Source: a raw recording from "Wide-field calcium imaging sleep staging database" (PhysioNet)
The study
A collection of GCaMP recordings from 12 mice at 16.81 Hz, which the authors divided into 10 s epochs and scored as wake, NREM sleep, REM sleep or artefact.

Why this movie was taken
It is one recording of many, from mouse Ms6. This minute was picked to hold a change of state if there was one, not for what it shows, so it may be uneventful. The authors scored 0-30 s as NREM sleep and 30-60 s as REM sleep, in 10 s steps, so the exact moment of change is not given. It is live widefield imaging of the whole dorsal cortex with the calcium sensor GCaMP; single cells are not resolved. Mid-grey is baseline, white +2.0% and black -2.0%, with one contrast for the whole movie; outside the brain is black. The front of the brain appears to be up. There are 504 frames over 60 s (about 0.12 s each), each the mean of 2 and enlarged 4-fold. Scale, GCaMP variant and genotype are not given. The whole-brain mean appears to have been removed, so shared slow waves are hidden and regions can look opposed. No stimulus is mentioned.

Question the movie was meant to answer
Does the pattern of cortical calcium signal over space and time differ between the scored states, and if so, where and when?

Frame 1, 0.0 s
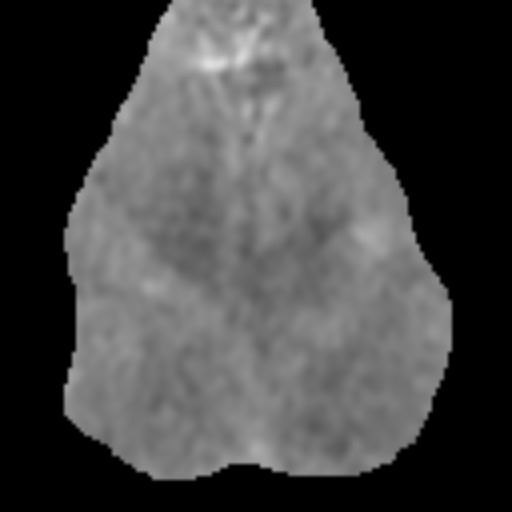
The dorsal cortex of mouse Ms6 is a sheet of two hemispheres meeting at the midline, with frontal and motor areas toward the nose, somatosensory areas at the middle and sides, retrosplenial cortex along the posterior midline and visual areas on either side of it. GCaMP brightens when calcium enters active cells, so each point sums many cell bodies and processes, smoothed by the sensor's kinetics. In NREM sleep, thalamocortical networks generally alternate between depolarised, firing up states and silent down states, which travel as slow waves. In REM, cholinergic drive from brainstem and basal forebrain rises while monoamine neurons fall quiet, and cortex becomes more desynchronised, with regional differences. The recording asks whether that switch reorganises activity across areas.

The authors score this moment as NREM. Activity is modest and spatially structured: paramedian cortex, probably motor and medial somatosensory, lies slightly below the brain mean on both sides, while small lateral patches sit slightly above it, suggesting bilaterally coupled networks. Posterior cortex stays near baseline. Because the mean is removed, a shared up or down state would be invisible, and relative dimness need not mean silence. The sharp frontal streaks follow vessel-like lines, so they may be haemodynamic or motion signals rather than neural firing.

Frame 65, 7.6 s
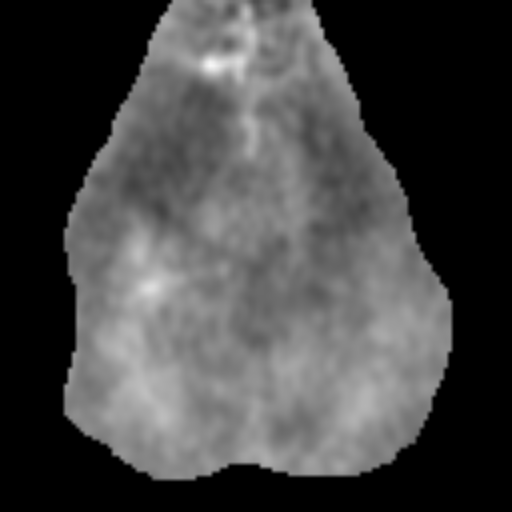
Still in scored NREM, frontal and posterior cortex trade places relative to the brain mean, mostly in bilateral patterns, and the exchange quickens. Around 1.3 s motor cortex dips while paired parietal-somatosensory patches rise. By 2.5 s frontal-motor cortex is the more active end, and medial visual and retrosplenial-border areas stay low to about 4.7 s. Then the ends swap repeatedly: motor cortex dips at 4.8, 5.4 and 6.0–6.2 s, with frontal rebounds and renewed medial visual dips between, the deepest at 5.6 s. By 7.3–7.6 s lateral frontal cortex is low on both sides, and somatosensory and lateral visual areas are high, most strongly in one hemisphere's somatosensory patch.

The mirror symmetry probably reflects callosal links and shared thalamic drive recruiting matching areas together. Swaps within 0.3–0.6 s would fit down states entering different regions at different times; they are too fast to be mainly blood-volume change, though mean removal makes the two ends look opposed. A sharp branching dip along a line resembling the coronal suture or large veins appears with several of these motor dips, and the frontal streaks flicker too, so vessels or slight movement probably contribute there.

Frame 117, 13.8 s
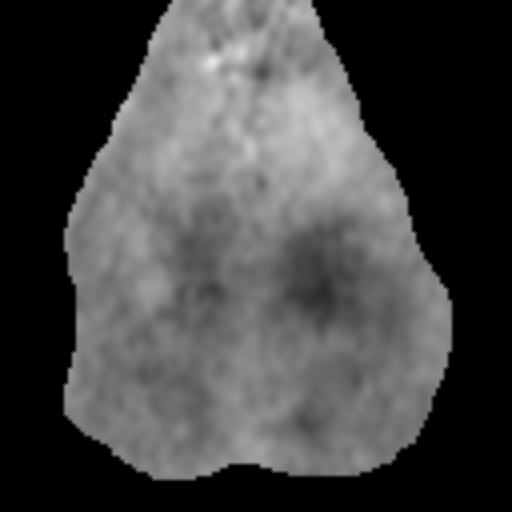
Cortex repeats the frontal-motor dip and then reverses its front-to-back balance, still within scored NREM. Lateral frontal-motor cortex sinks several times after 7.6 s, most deeply at 10.1–10.6 s, to nearly 1% below the brain mean on both sides, while posterior cortex is raised. It swings to about 0.5% above the mean by 10.9 s as medial visual cortex drops, one of the fastest exchanges so far, as if frontal networks left a shared down state while visual ones entered one. By 13.8 s frontal cortex is above the mean and medial somatosensory-parietal cortex below it, much more deeply in one hemisphere. The opposite hemisphere's somatosensory patch stays bright to about 11 s and then fades.

A small paramedian motor focus shines in the less active frontal field of one hemisphere at 8.1–8.6 and again at 10.0–10.4 s. It may be a separate motor or cingulate domain, or a vessel.

The sharp, branching dip along the suture-like line comes and goes with the motor dips to about 12 s, so a single brief movement does not explain it. Its thin course across functional areas still points to vessels or the skull, so the broader signals need caution too.

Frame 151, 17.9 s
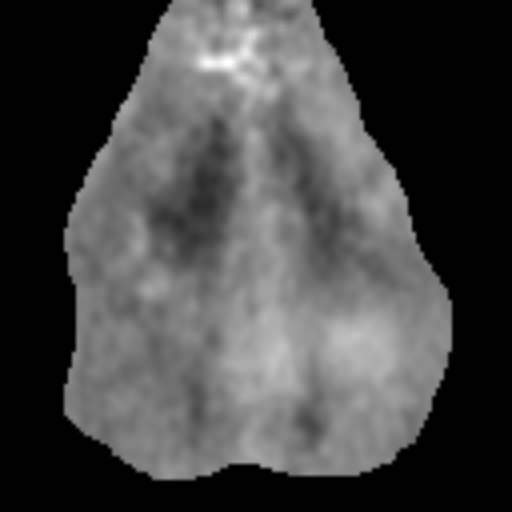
Still in scored NREM, the low point of cortical activity shifts from parietal to visual and then to sensorimotor cortex. Lateral frontal cortex stays mostly above the brain mean to about 17.1 s, with a pause near 16 s when regional contrast is weak, as the lopsided parietal dip broadens backward. Medial visual areas then fall on both sides and reach their lowest at 16.9 s, when frontal cortex peaks about 1% above the mean. This split reverses within about half a second: paramedian motor-somatosensory cortex joins the dip at 17.2 s and forms paired bands from 17.4 s, while the visual dip recedes and retrosplenial cortex and one hemisphere's posterior parietal-lateral visual patch sit above the mean.

This order would fit down states reaching posterior and then anterior bilateral networks. At 17.2 s the two dips coexist, so this looks more like a handover than one continuous front, although mean removal could exaggerate the opposition. The small medial visual spot that persists in one hemisphere may include a vessel signal. The frontal streak stays bright throughout, so it probably reflects vessels or motion.

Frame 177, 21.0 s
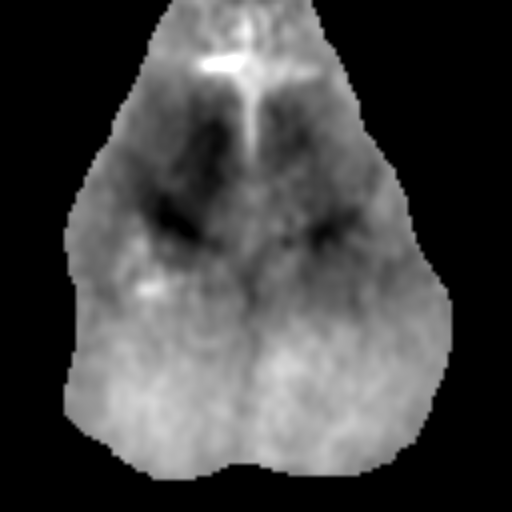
Cortex settles into a repeated front-to-back split, still in scored NREM. Paramedian motor-somatosensory areas stay below the brain mean on both sides to 19.0 s, broken at 18.6 s by a brief dip in one hemisphere's parietal and medial visual cortex, while retrosplenial and posterior cortex rises. The contrast weakens at about 19.4 s, then builds to the strongest split so far at 20.0–20.3 s, with motor cortex about 1.4% low on both sides and posterior cortex broadly raised. At 20.4–20.6 s the low point moves to one hemisphere's parietal cortex, with weaker medial posterior dips. By 20.7–21.0 s motor-somatosensory cortex drops sharply again on both sides.

This would fit anterior-dominant down states recurring within about 0.8 s, each frontal recovery passing through a more posterior, lopsided dip. Posterior cortex may be activating, or merely falling less than the mean.

The vessel-like frontal-midline cross brightens with the 21.0 s dip, too fast for slow blood-volume change alone; subtracting a falling brain mean could brighten vessels that carry little neural signal.

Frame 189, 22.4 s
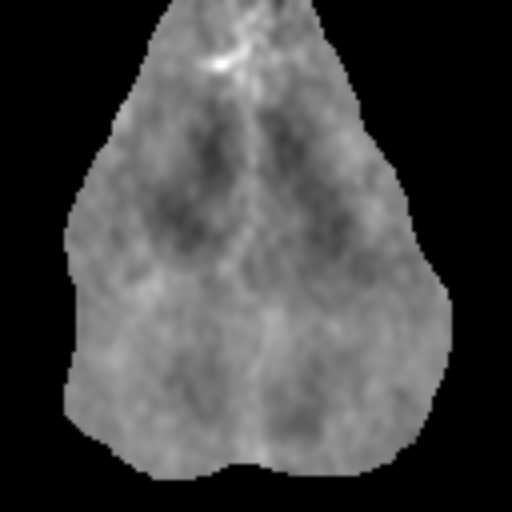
Motor-somatosensory cortex stays the low end of the NREM pattern, while the posterior rise that opposed it collapses. The paired anterior dip halves by 21.2 s, deepens again at 21.5–21.7 and at 22.0–22.2 s, and eases only slightly by 22.4 s. These relapses, about half a second apart, would fit repeated down states in the same bilateral network at roughly 2 Hz, within the delta range.

Between 22.2 and 22.4 s posterior cortex loses its raised level and medial visual areas fall slightly below the mean on both sides, while the retrosplenial midline stays above. Paramedian motor cortex is still about 0.8% low. Visual networks may be joining the low state before frontal ones have recovered, the reverse of the order at 16.9–17.9 s, or the mean may simply have shifted.

The frontal cross does not track the dip closely, being weaker at 21.7 s despite a strong dip, so mean subtraction alone does not explain it.

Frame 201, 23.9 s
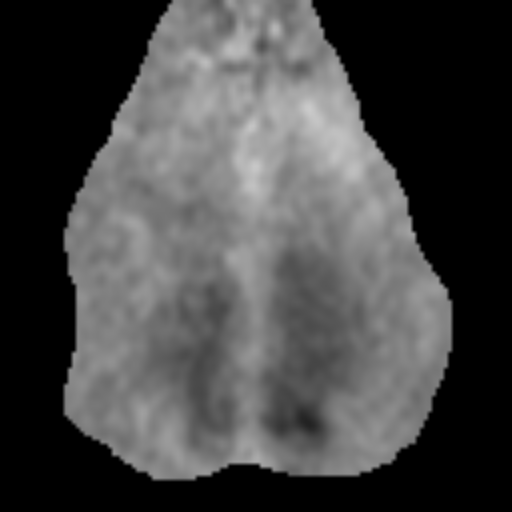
Cortex, still in scored NREM, passes its low point backward from motor to parietal and visual areas, then switches to a strong posterior dip. Frontal-motor cortex recovers first: by 22.9 s the deepest signal lies in somatosensory-parietal cortex, farther back in one hemisphere, and by 23.1 s medial visual areas are low on both sides as the anterior dip weakens. At this finer sampling, the order fits a down state travelling front to back, as is common for slow waves in other recordings, though staggered local down states or a changing mean could mimic it.

The sequence is not one clean sweep. Visual cortex largely recovers by 23.4 s while parietal cortex stays low, and contrast is weak at 23.6 s. By 23.9 s medial parietal-visual cortex drops on both sides, probably in a new event, while frontal cortex rises above the mean, more in one hemisphere.

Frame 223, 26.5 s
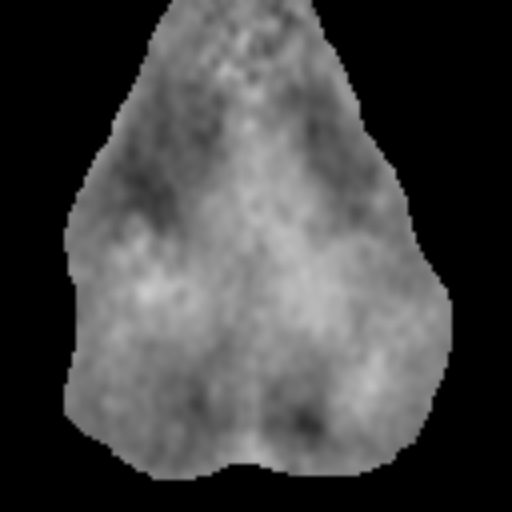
Cortex, still in scored NREM, alternates between anterior and posterior low points about every half second to second. The posterior dip of 23.9 s largely lifts by 24.3 s as motor-somatosensory cortex drops on both sides. The low point then moves into parietal-visual cortex at 24.7 s, chiefly in one hemisphere, and into medial visual cortex on both sides by 25.2 s. This repeats the front-to-back order seen at 22–23 s, strengthening the case for travelling or sequentially recruited down states, although samples 0.4 s apart could alias faster events.

The next anterior dips, at 25.6 and 26.5 s, occupy lateral frontal-motor cortex and spare paramedian motor areas, so a different bilateral network probably leads. Between them, visual cortex drops strongly at 26.0 s. By 26.5 s somatosensory-parietal cortex is above the mean, though mean subtraction may exaggerate the opposition.

One hemisphere's medial visual spot outlasts these swings, so a vessel may contribute. Nothing here yet marks a move towards REM.

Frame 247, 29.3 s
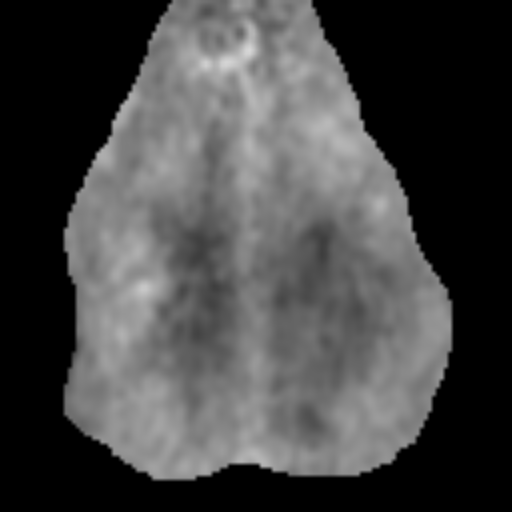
Cortex, scored NREM up to 30 s, goes through a quieter stretch and then makes broad bilateral parietal dips. At 27.0 s lateral frontal and medial visual areas are low together, so the two ends need not alternate. Both then weaken, and between 27.4 and 28.4 s the strong front-to-back swings are absent, although one hemisphere's parietal cortex still dips briefly at 27.9 and 28.3 s. Slow waves might be waning, but they could equally be spread evenly and removed with the mean.

At 28.7 s medial parietal cortex drops on both sides, recovers by 29.0 s and drops again at 29.2–29.3 s, now with medial somatosensory cortex, while lateral frontal cortex recovers. Local down states about half a second apart probably recruit neighbouring and matching areas, so NREM-like dynamics seem to persist close to the scored switch.

One hemisphere's lateral somatosensory patch stays above the mean throughout. The thin oblique dips at 27.4–27.9 s follow the suture-like line seen earlier, so vessels or motion probably contribute there.

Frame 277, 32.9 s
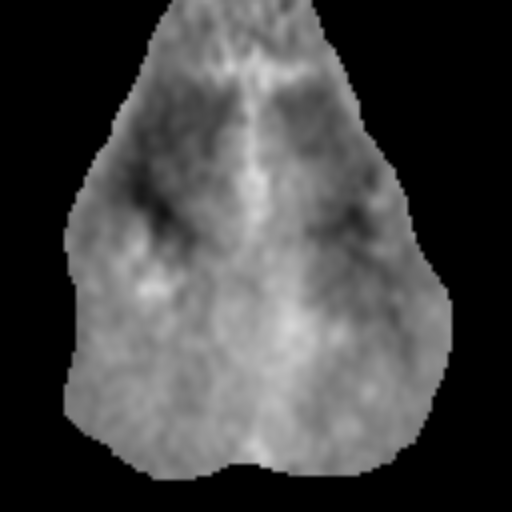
Cortex does not switch at the scored NREM–REM boundary; NREM-like dips continue for nearly three seconds, and then the pattern flips abruptly. Paired somatosensory-parietal dips, with medial visual ones at 29.9 s, weaken by 31.1 s and return at 31.7 s and again at 32.4–32.8 s, so local down-state-like events probably run on into scored REM.

Meanwhile paramedian motor cortex rises above the brain mean at 31.1–31.9 s, more in one hemisphere, and the rise then narrows to the midline. Between 32.8 and 32.9 s lateral frontal-motor cortex falls by nearly 1% on both sides as retrosplenial and medial visual cortex jumps from low to raised. In other mice, occipital and retrosplenial activation with suppressed motor cortex marks REM and becomes commoner over the 20 s before it (PMC9653484); this brain shows the pattern arriving as a step, without a clear ramp.

The sharpest dips at 32.9 s follow the suture-like oblique line, and the frontal-midline cross is bright. Blood volume rises strongly in REM (PMC7758068), but slow dilation could not produce a step this fast; a twitch could add to the neural change.

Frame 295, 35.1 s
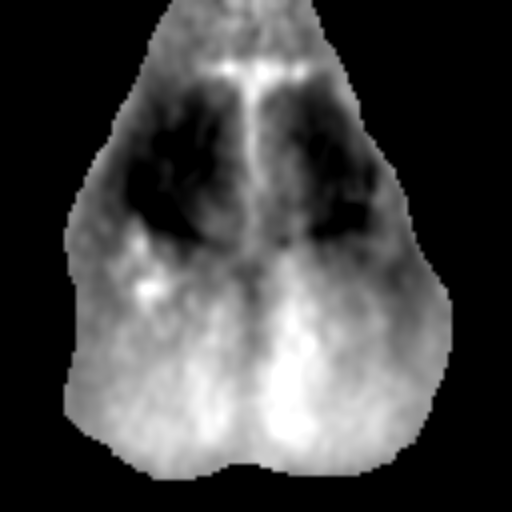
Cortex now holds one front-low, retrosplenial-high pattern for nearly two seconds instead of alternating front to back, then abruptly intensifies it. From 33.0 to 34.7 s, in scored REM, lateral frontal-motor cortex stays below the brain mean, more in one hemisphere, while retrosplenial cortex stays raised, also lopsidedly, and medial visual cortex rises more weakly. Parietal cortex is less settled: it dips on both sides at 34.1 s and in one hemisphere at 34.6 s, so NREM-like local events have not wholly stopped.

Between 34.7 and 35.1 s, over three successive samples, frontal-motor cortex plunges on both sides almost to the display limit, and medial visual cortex rises strongly beside the midline. Frontal networks may enter a shared down state, since slow oscillations can occur in cortex during REM (PMC7758068), or posterior networks may be driven: pontine waves are followed by occipital activation in mouse REM (PMC9653484). Mean subtraction would exaggerate the opposition.

Blood volume lags neural activity by over a second in REM (PMC7758068), so it cannot explain a change within 0.4 s, but the dip's sharp rear edge follows the suture-like line, so a twitch or vessels may contribute.

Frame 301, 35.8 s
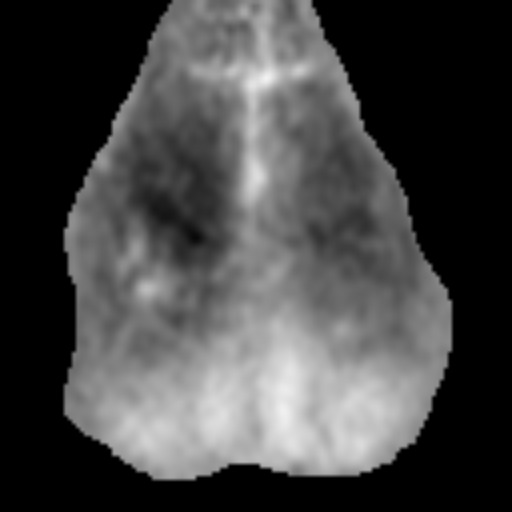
Frontal-motor cortex recovers partway from its shared dip in about half a second, to roughly 1% below the brain mean laterally, its level before the plunge. Medial visual cortex eases much less: it is still 1–1.3% above the mean, well over its earlier level, so only the frontal half of the 35.1 s event is a transient. The dip holds at full depth to about 35.2 s, then eases. It recovers sooner in one hemisphere and lingers in the one with the bright lateral somatosensory patch. This would fit a bilateral down state whose neurons resume firing at slightly different times on each side, over posterior activity that has stepped up.

As the front recovers, parietal and anterior retrosplenial cortex loses its raised level and parts of lateral parietal cortex slip below the mean, while visual and posterior retrosplenial cortex stays high. Activity may be contracting toward the back, but a recovering mean would also lower the posterior signal.

The smooth recovery makes a brief twitch less likely, but the last dark strip follows the suture-like line, so vessels probably contribute.

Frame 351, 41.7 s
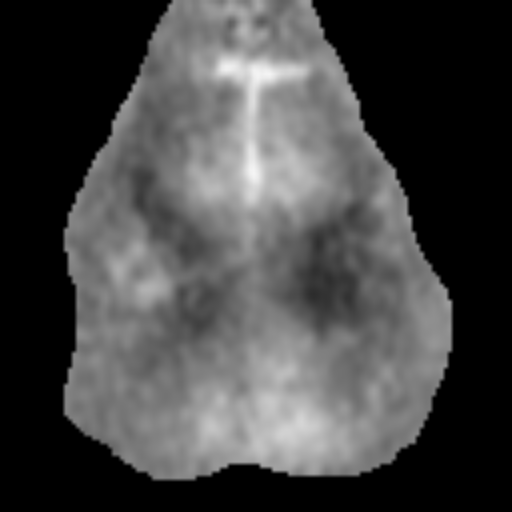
Cortex, in scored REM, holds a steady front-to-back split for about three and a half seconds, the longest such pattern so far, and then loses its frontal half. Medial visual and retrosplenial cortex is strongly above the brain mean beside the midline to about 39.5 s, with retrosplenial signal higher in the hemisphere opposite the lateral somatosensory patch, while frontal-motor cortex stays low on both sides. The raised area narrows from most of visual cortex to paramedian bands. This strengthens the REM-like reading: pontine and hippocampal input could sustain posterior activity, though nothing here reports that input, mean subtraction could exaggerate the contrast, and vessels may deepen the oblique dips.

The front then changes network while the back weakens but does not let go. From 39.6 s paramedian motor cortex is near the mean, and lateral visual cortex falls back to it, yet medial visual cortex remains around 1% above the mean. By 41.7 s paramedian motor cortex is raised on both sides and somatosensory-parietal cortex is low, so REM-scored activity probably shifts between frontal and parietal networks over a persisting occipital drive.

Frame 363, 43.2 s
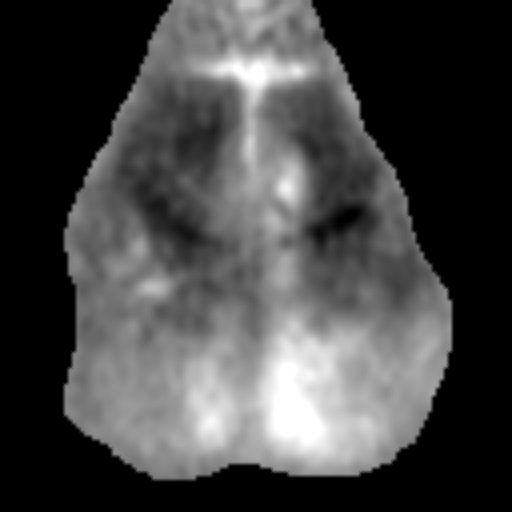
In scored REM, cortex passes from a motor-over-parietal pattern back to the front-low one of 35–39 s, now with a one-sided frontal focus. Paramedian motor cortex stays raised on both sides to about 42.2 s while somatosensory-parietal cortex is low. That dip eases by 42.5 s. Lateral frontal-motor cortex then falls on both sides, and medial visual cortex, already raised, climbs from about 1% to nearly 2% above the mean by 43.2 s, again with a wider retrosplenial rise in the hemisphere opposite the lateral somatosensory patch. The return suggests a recurring REM network state, probably strengthened posterior drive.

The paramedian motor rise does not simply end: it fades in one hemisphere and sharpens into a small focus in the more active one, peaking near 43.0 s and joined to posterior cortex by a weak medial strip. Secondary motor, cingulate and retrosplenial areas are interconnected, so they may be activating together. A weaker focus shone at the same place at 8–10 s in scored NREM, also while the surrounding frontal cortex was low, so it need not be a REM feature and could be a vessel or an area spared by the frontal dip. The darkest oblique bands still follow the suture-like line.

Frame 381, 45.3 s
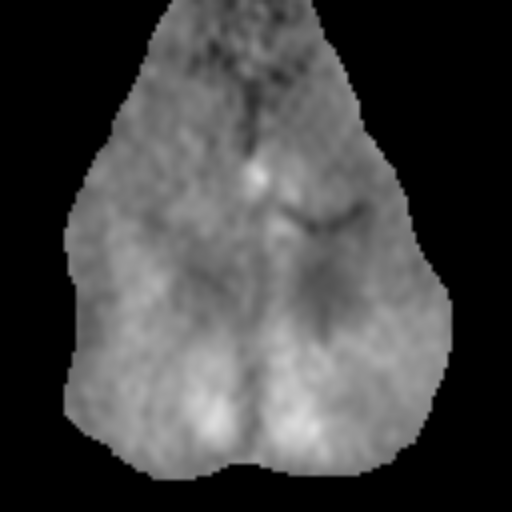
Cortex, in scored REM, keeps its posterior-dominant pattern for about two more seconds, then quickly loses the frontal half of it. Frontal-motor cortex is lowest at about 43.5 s, recovers unevenly, is still low at 45.0 s and is close to the brain mean by 45.3 s. Visual and retrosplenial activity outlasts the frontal dip: it spreads into lateral visual cortex and becomes more even between hemispheres by 44.3 s, then shrinks to paired medial visual patches that are still more than 1% above the mean at 45.3 s. Posterior drive probably continues as frontal networks resume firing, though a shifting mean could contribute.

At 45.2–45.3 s a parietal dip appears, mainly in the hemisphere opposite the lateral somatosensory patch. It may be a local down state.

The one-sided paramedian motor focus fades as a midline spot persists beside it. Because that spot lies at the end of the vessel-like streak, it need not be cingulate activity. The frontal cross fades before the frontal dip and then reverses sign, so vascular or motion signals probably contribute.

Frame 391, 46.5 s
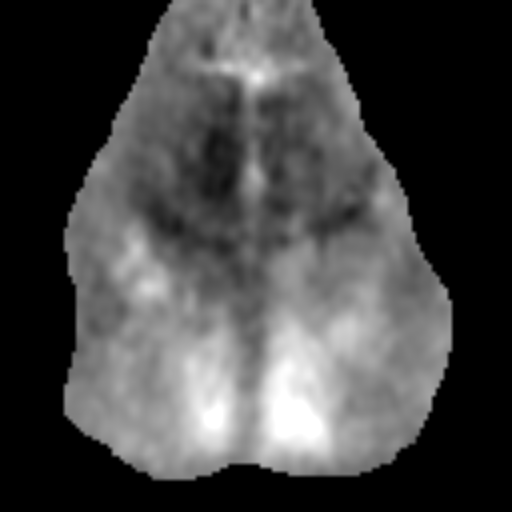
In scored REM, frontal-motor cortex falls again over posterior activity that never left, so only the frontal half of the pattern had lapsed, for less than a second. The one-sided parietal dip is gone by 45.6 s, so any local down state there was short, and an area just behind it then rises above the brain mean. The opposite hemisphere's lateral somatosensory patch also rises, while paired medial visual activity stays more than 1% above the mean throughout.

Motor cortex dips first on one side: the paramedian area in the hemisphere with the somatosensory patch is already about 0.7–0.8% low from 45.6 s, with the other side much nearer the mean, and briefly eases at 46.3 s. By 46.5 s frontal-motor cortex drops on both sides, still deeper there, as posterior cortex rises further. This resembles the 35.1 s event and would fit recurring shared frontal down states over sustained posterior drive, or motor suppression with a phasic occipital surge, as reported in mouse REM (PMC9653484).

A drop within about 0.2 s is fast for many GCaMP variants to decay, and the frontal cross brightens with it, so a REM twitch or mean subtraction may contribute.

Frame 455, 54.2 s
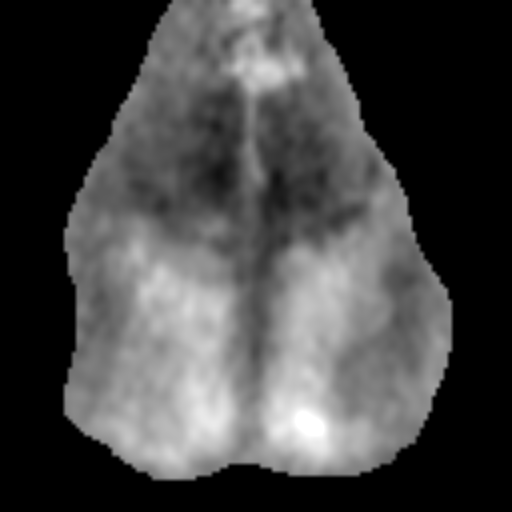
In scored REM, cortex shows its most persistent posterior-dominant pattern yet: medial visual cortex stays above the brain mean and frontal-motor cortex below it without a break for nearly eight seconds. The frontal dip deepens to its lowest at 46.8–47.1 s, when lateral frontal cortex is about 1.4% low on both sides, then settles at a moderate level. Contrast eases near 49.0 s and recovers within half a second, so the state is modulated rather than lost.

The raised area extends forward into medial parietal cortex, first in the hemisphere opposite the lateral somatosensory patch from about 46.8 s, where it surges to nearly 2% above the mean around 51.8 s, then more gradually in the other, reaching a similar level by 53.7–54.2 s. As that patch eases and the frontal dip evens out, the hemispheres become more alike. Sustained pontine, cholinergic or hippocampal drive may be recruiting adjoining association areas, but no such input is recorded here.

The frontal drop at 46.5 s now looks less like a brief down state than a return to lasting lower relative activity. Midline darkening probably includes absorption by blood in the sagittal sinus, and mean subtraction could deepen the frontal dip.

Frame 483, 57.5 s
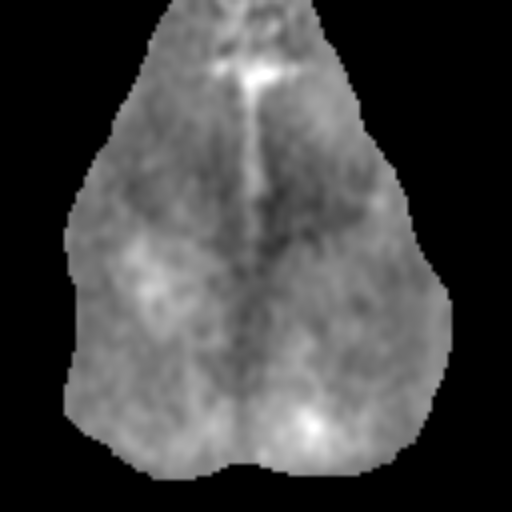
In scored REM, cortex keeps its posterior-dominant pattern until about 55.8 s, then lets roughly half of it fade over the next second or so. Retrosplenial-border, medial visual and medial parietal areas are raised on both sides at 55.2 s, with frontal-motor cortex low. Visual cortex eases first in one hemisphere, leaving parietal peaks at 55.7–55.8 s. Frontal cortex then drifts from about 0.8% to 0.4% below the brain mean and the parietal rise shrinks, but medial visual cortex is still clearly raised on both sides at 57.5 s, so posterior drive is probably weaker rather than gone, though a shifting mean could contribute.

The fading is uneven. By 57.5 s one hemisphere keeps a somatosensory-parietal focus, while the other keeps the lower motor signal and the small, bright medial visual spot, which has outlasted other swings and may include a vessel. Tissue beside the retrosplenial midline falls below the mean, in a band that looks wider than the sinus alone.

The frontal cross brightens as the frontal dip shrinks, again arguing against mean subtraction alone. Earlier weakenings reversed, so this need not mark REM's end.

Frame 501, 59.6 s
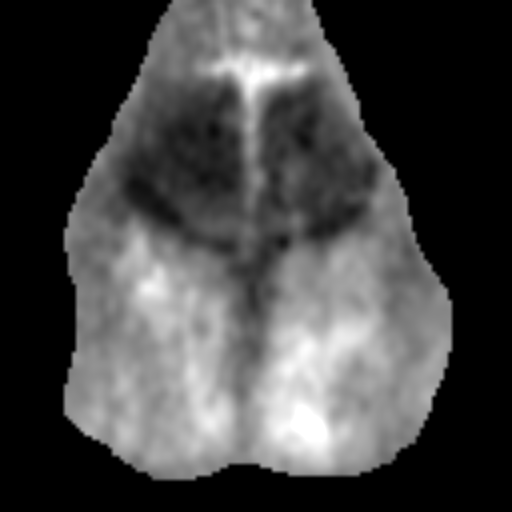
In scored REM, cortex rebuilds its full posterior-dominant pattern, so the waning at 57.5 s was a partial lapse: medial visual cortex stayed raised throughout. Frontal-motor cortex dips slightly on both sides at 57.8 s, hovers at about half a percent below the brain mean to 59.0 s, lower in the hemisphere with the somatosensory focus, and then drops from 59.1 s to more than 1% low by 59.6 s, as retrosplenial and medial parietal cortex rises, more in the opposite hemisphere. Frontal down states may be recurring over continuing posterior drive, though mean subtraction could deepen the opposition. At 59.4 s a small paramedian motor focus appears briefly in the more active hemisphere, where one shone at 43 s.

The suture-like line stays dark at 58.2–58.9 s while neighbouring motor cortex partly recovers, and the frontal cross stays bright, so vessels or slight movement probably contribute to both.

Across this minute, scored NREM shows anterior and posterior dips trading places within about a second, whereas scored REM, after a step at about 32.9 s, keeps one posterior-high, frontal-low bias for the rest of the time, varying mainly in its frontal half. One transition in one mouse cannot show that this is general.

